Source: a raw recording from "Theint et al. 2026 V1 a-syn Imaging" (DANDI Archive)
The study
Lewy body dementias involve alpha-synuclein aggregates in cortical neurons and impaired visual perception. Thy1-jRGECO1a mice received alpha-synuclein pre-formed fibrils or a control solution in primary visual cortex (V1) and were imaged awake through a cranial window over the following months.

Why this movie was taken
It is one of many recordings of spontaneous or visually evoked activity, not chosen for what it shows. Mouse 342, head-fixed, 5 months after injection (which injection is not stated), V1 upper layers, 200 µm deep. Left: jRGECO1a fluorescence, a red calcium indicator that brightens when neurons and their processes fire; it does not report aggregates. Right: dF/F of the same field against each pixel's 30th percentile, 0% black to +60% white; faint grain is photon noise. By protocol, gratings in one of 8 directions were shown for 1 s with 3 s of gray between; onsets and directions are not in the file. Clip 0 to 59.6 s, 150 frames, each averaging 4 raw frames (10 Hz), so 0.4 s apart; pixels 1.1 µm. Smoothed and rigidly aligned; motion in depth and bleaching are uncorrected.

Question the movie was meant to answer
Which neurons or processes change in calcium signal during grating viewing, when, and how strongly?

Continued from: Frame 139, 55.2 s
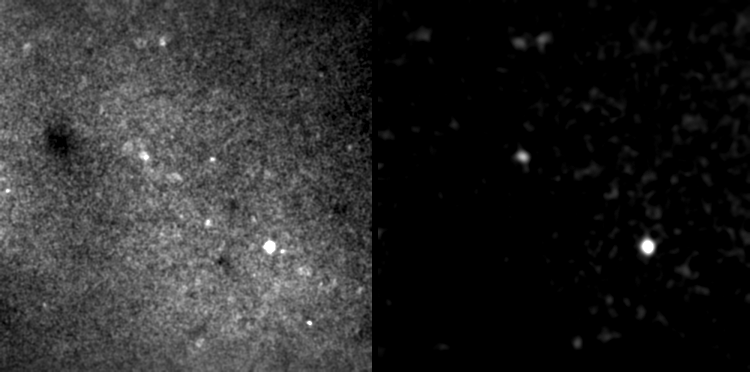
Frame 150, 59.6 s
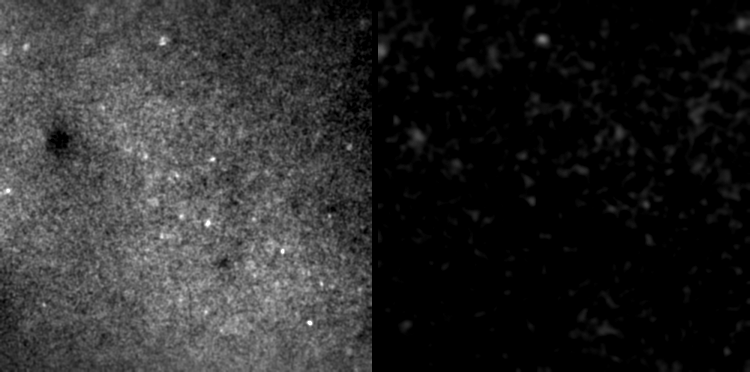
The strongly firing lower-right neuron and its neighbour overlap and then fall silent, and the circuit returns to weak, scattered activity. The first cell stays near or at the top of the scale from 55.2 to 55.6 s, is still strong at 56.0 s and is almost gone by 56.4 s. With jRGECO1a losing half its signal in under 0.2 s, that plateau means it kept spiking for most of a second and then stopped. Its neighbour, silent at 55.2 s, saturates already at 55.6 s and again at 56.0 s, has fallen by more than half at 56.4 s, and fires again more weakly at 57.2 to 57.6 s. Both cells are thus active together at 55.6 and 56.0 s. A diagonal group to the upper right joins at 56.0 s.

The neuropil rises broadly at 58.0 s without many strong cells, as weak shared input or arousal would produce. The fine raw structure also departs slightly from usual in that frame, so a small axial shift may add to it. It dims from below by 58.8 s and is low at 59.6 s. The patch of left-sided signal at 56.0 s is local and does not amount to a shared rise.

The 58.0 s rise fits the 4 s series. Individual cells fire at many phases, so which of them answered a grating cannot be told, and any fibril effect is unproven.

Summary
In upper-layer V1, probably layer 2/3, spikes open voltage-gated calcium channels. jRGECO1a brightens in somata and neurites, then dims quickly as calcium is cleared; in Thy1-jRGECO1a lines the half-decay was 0.11 to 0.18 s (PMC6181368). Over the minute, a small, changing set of cells fired at many different moments, against a shared neuropil signal that rose and fell with a 4 s rhythm. The neuropil rose clearly at 2.0, 10.0, 14.0, 18.0, 22.0, 26.0, 34.0, 42.0, 46.0, 54.0 and 58.0 s, was already up from 29.2 and 49.6 s in two cycles, and had no clear rise at 6.0 and 38.0 s. On average it gained about 6% for one frame and sank about 3% below its trend 0.8 to 1.2 s later. Strong rises at 4.8, 29.2 and 32.0 s began off this cycle. Field-wide drops at 6.8, 16.8, 22.8 and 34.8–35.2 s left the fixed puncta sharp, so they were probably pauses in shared activity rather than shifts in depth. A right-edge cell fired in two bouts (7.2–9.6 and 11.2–13.2 s), a row of lower-right cells together at 50.8–51.6 s, and two lower-right neighbours at 55.2–56.0 s. By 59.6 s only weak, scattered signals remained.

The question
The movie answers this partly. The shared neuropil signal is the best candidate for a grating response: its 4 s period matches the protocol, independently shifting the cycles almost never reproduced so strong a pattern, and two recordings of the same mouse before a black screen, at shallower depth a month earlier, had none. Of three other mice viewing gratings, one showed a clear 4 s pattern. Onsets and directions are missing, so onset, offset and movement or arousal triggered by the stimulus cannot be separated. The rise scaled with tissue brightness, so a uniform leak of screen light is unlikely. Individual cells are less clear: their onsets were not concentrated at the neuropil phase, and direction preference cannot be judged. The best-supported cell events are the right-edge cell, the central cell (14.0–14.4 s), the lower-right cell (47.6–49.6 s), the lower-right row and the two neighbours. Many sites reached the 60% ceiling, so true peaks cannot be ranked. Small focus shifts may affect 14.0, 27.6–28.0, 30.0–33.2 and 58.0 s. Fibril effects cannot be judged.

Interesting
1. The shared neuropil follows a 4 s rhythm while single cells seem irregular. In healthy mouse V1, neuropil also responds to gratings more reliably than cells do (PMC5519560). I am confident of the rhythm, moderately so that it is visual. Stimulus timestamps with pupil and running records would test this, and comparing its size between fibril and control mice would show whether shared input is spared.

2. Some neurons signal strongly while neuropil is low (11.2, 48.4 and 55.2 s), and the fixed structures argue against motion as the cause of the low neuropil. Their firing may be partly uncoupled from shared input; I am confident in the local activity, less so in uncoupling. Cell-to-neuropil correlations over longer recordings would test it.

3. Several compact raw puncta stay bright from 0.0 to 59.6 s with little dF/F. jRGECO1a is known to accumulate in lysosomes of these mice without disease (PMC6181368), so the puncta are not evidence of pathology. LAMP1 and phospho-synuclein staining of the same field, in fibril and control mice, would show whether their number changes with aggregates.

